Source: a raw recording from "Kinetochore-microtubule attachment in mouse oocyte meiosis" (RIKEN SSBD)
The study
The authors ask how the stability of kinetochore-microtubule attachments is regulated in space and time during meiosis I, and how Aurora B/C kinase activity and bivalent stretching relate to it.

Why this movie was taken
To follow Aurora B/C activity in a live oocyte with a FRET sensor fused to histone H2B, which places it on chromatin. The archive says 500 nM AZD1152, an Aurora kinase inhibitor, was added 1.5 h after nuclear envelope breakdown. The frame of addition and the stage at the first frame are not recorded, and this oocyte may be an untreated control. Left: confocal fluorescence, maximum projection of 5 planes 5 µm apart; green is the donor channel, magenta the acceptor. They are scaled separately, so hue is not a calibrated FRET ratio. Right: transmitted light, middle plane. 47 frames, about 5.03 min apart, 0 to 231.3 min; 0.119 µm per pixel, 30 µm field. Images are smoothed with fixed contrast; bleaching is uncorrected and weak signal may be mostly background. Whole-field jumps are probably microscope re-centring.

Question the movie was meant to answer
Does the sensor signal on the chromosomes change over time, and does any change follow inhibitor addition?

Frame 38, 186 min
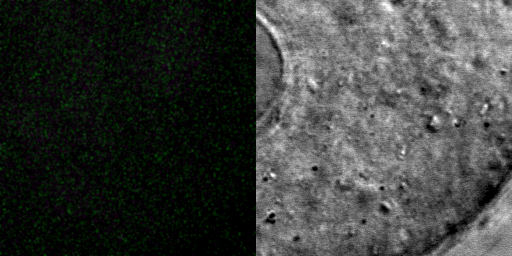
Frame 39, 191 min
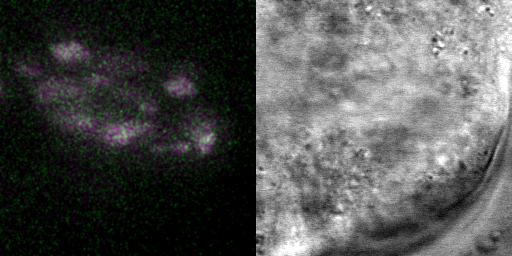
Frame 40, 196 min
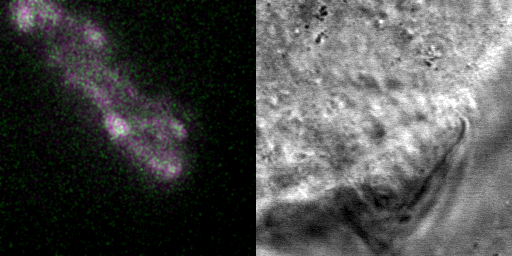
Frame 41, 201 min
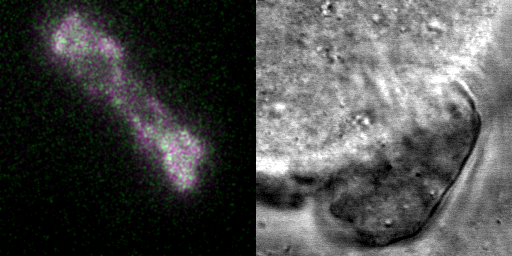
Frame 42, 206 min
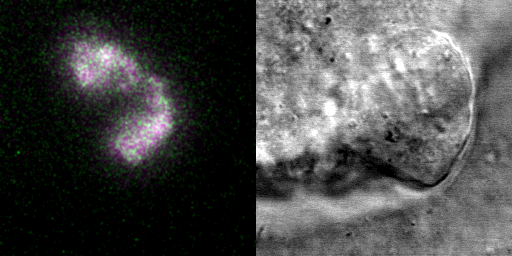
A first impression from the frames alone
Scattered bivalents collapse abruptly into one body after three hours of dispersal, without passing through a recognisable plate. Seen: separate masses spread over about 25 µm persist to 181 min. A continuous band is present by 196 min, a 27 µm dumbbell with looped ends at 201 min, a C at 206 min and a folded mass at 211 min. Length falls from about 27 to 15 µm while total signal stays nearly constant from 201 min. Earlier notes report similar band-to-C sequences in siblings. Known: mouse oocyte bivalents usually form a prometaphase belt and then congress. Inference: a wide ring of bivalents, oblique at 191 min and edge-on at 196 to 201 min, may contract or buckle as a unit, like a closing loop, instead of bivalents congressing one by one. Bending of a spindle, cell deformation and pathological clumping remain alternatives.

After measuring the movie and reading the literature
Probably a failed division, not plate formation
Scattered chromosomes in a mouse egg merged into one band that pinched into two lobes beside a polar-body-like bulge and then shrank back into one mass, which probably reflects the already known failed division of eggs lacking Aurora B/C activity, although the drug treatment of this egg is not recorded.

Not testable first: whether this oocyte got the drug, its spindle, its furrow and the 3D chromatin shape. No known control was available. The cause below is inferred.

The first reader saw chromosomes stay scattered for three hours and then gather, and proposed a ring closing like a loop. The gathering is real. At 181 min nine segmented objects spread over about 30 µm; at 191 min nearly all chromatin is one object. The frame between is blank, so abruptness within 10 minutes was not observed. From 201 min, with signal constant within about 12%, a 26 µm dumbbell becomes a C and then a 13 µm folded mass.

The transmitted panel changes the reading. The cortex is smooth at 181 min, bulges at 196 min and forms a polar-body-like protrusion at 201-206 min, with one chromatin lobe projecting over it. The fused band develops a waist then: middle-to-lobe mass falls from 0.92 to 0.26 before the mass folds. I first also claimed that the halves move apart. That failed its control, because scattered bodies gave even larger separations, and I withdraw it.

Counts over four oocytes are mixed. Late merging occurs in 4 of 4. The waisted dumbbell followed by shortening occurs in 2 of 4, this one and L19. L25 instead shortens steadily from a 17 µm rod to a ball with little waist, which suits contraction as a unit better than a two-lobed stretch. L13 leaves the frame and cannot be scored. A cortical bulge is seen in 3 of 4 and not in L13; later loss of the bulge in 2 of 4, in re-centred fields.

The most likely account for this oocyte, about 72%, is attempted meiotic exit with unaligned chromosomes, a protrusion without successful division, and recoil. Balboula and Schindler, the nearest paper opened, report misaligned chromosomes and polar bodies that begin and are retracted when Aurora B and C are both disrupted, and compare this with AZD1152. Protrusion without furrowing is cited for such oocytes. Ring contraction is about 12% and may also follow a failed exit; damage about 10%; tilt alone about 5%.

The sensor ratio has no clear step here, so it does not show treatment. Projection could produce part of the merging and shortening, but hardly the bulge in the single transmitted plane. The source paper could not be opened. What is left as new is a shape sequence in 2 of 4 oocytes. The observation is fair, the explanation ordinary, and I score it low.

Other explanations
1) Ring or band contracting or buckling as a unit, as the first reader proposed: about 0.12. For: oblique loop-like outline at frame 39; L25 shortens steadily from a 17 µm rod to 7.6 µm with little waist. Against in this movie: a waist and a cortical protrusion appear before shortening, and no plate follows. No 3D ring fit is possible from projections. This is not exclusive: chromatin may contract as a unit after failed exit.
2) Dying or photodamaged oocyte with chromatin clumping: about 0.10. For: irregular cortex (main frames 43-45, L25 frames 34-42) and compaction to a ball in L25. Against: a polar-body-like protrusion with a lobe over it, and a similar order in L19. No viability marker.
3) Tilt or bending of an unchanged object as the sole cause: about 0.05. For: 5-plane maximum projection, plus movement of field and cell. Against: dumbbell, C and folded outlines with constant signal and Rg more than halved. Tilt may explain part of the shortening.
4) Different oocyte after the blank frame 38: about 0.01. For: the stage jump. Against: acceptor signal 2399 before and 2125 after.

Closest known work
NEAREST, opened: PMC3937256 (Balboula & Schindler 2014, passages read). Same: mouse meiosis I, unaligned chromosomes, polar bodies started then retracted when Aurora B and C are both disrupted, said to be reminiscent of AZD1152 and ZM447439. Different: dominant-negative mutant; univalents shown; the passages read do not describe band > dumbbell > C geometry. Left as new: only that geometry, in 2 of 4 oocytes.
PMC4534787 (Yang et al. 2015 review, passages read): kinase-dead Aurora-C and high-dose ZM447439/AZD1152 give misalignment, premature segregation and cytokinesis failure.
PMC6168559 (Wei 2018, passages read): Cdk1 inactivation drives protrusion; anaphase failure traps chromosomes in the furrow. Different: flavopiridol, no FRET sensor.
PMC12056248 (passages read): 100 nM AZD1152 as AURKB/C inhibitor; no such collapse in the passages read.
PMC2903667 (Yang 2010): tried, not in the open collection; known only through citations.

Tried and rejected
Halves moving apart: withdrawn after the scattered-frame and uniform-rod comparison. Inhibitor step in the sensor ratio: none in L24, so it cannot date drug addition; L13 alone changes strongly (0.74 to about 1.65 in 45 min), unexplained, and its display ratio is not comparable between movies. Geodesic length 29.6 > 27.2 > 19.9 > 13.8 µm (frames 40-43) not taken as true shortening: paths cut corners in folded shapes and the image is a projection. Ring fitting not possible without planes. Frames 38 and 47 excluded as mis-centred.
ARTEFACTS: projection can merge bodies at different depths, alter the outline and shorten a tilted band; 5 µm plane spacing can miss chromatin. It is unlikely to make the cortical bulge, which is in the single transmitted plane. Smoothing blurs separate bodies together. Saturation is below 1% to frame 43, 7-9% in frames 44-45. No averaging over time was used; the 5-minute interval hides intermediate steps.

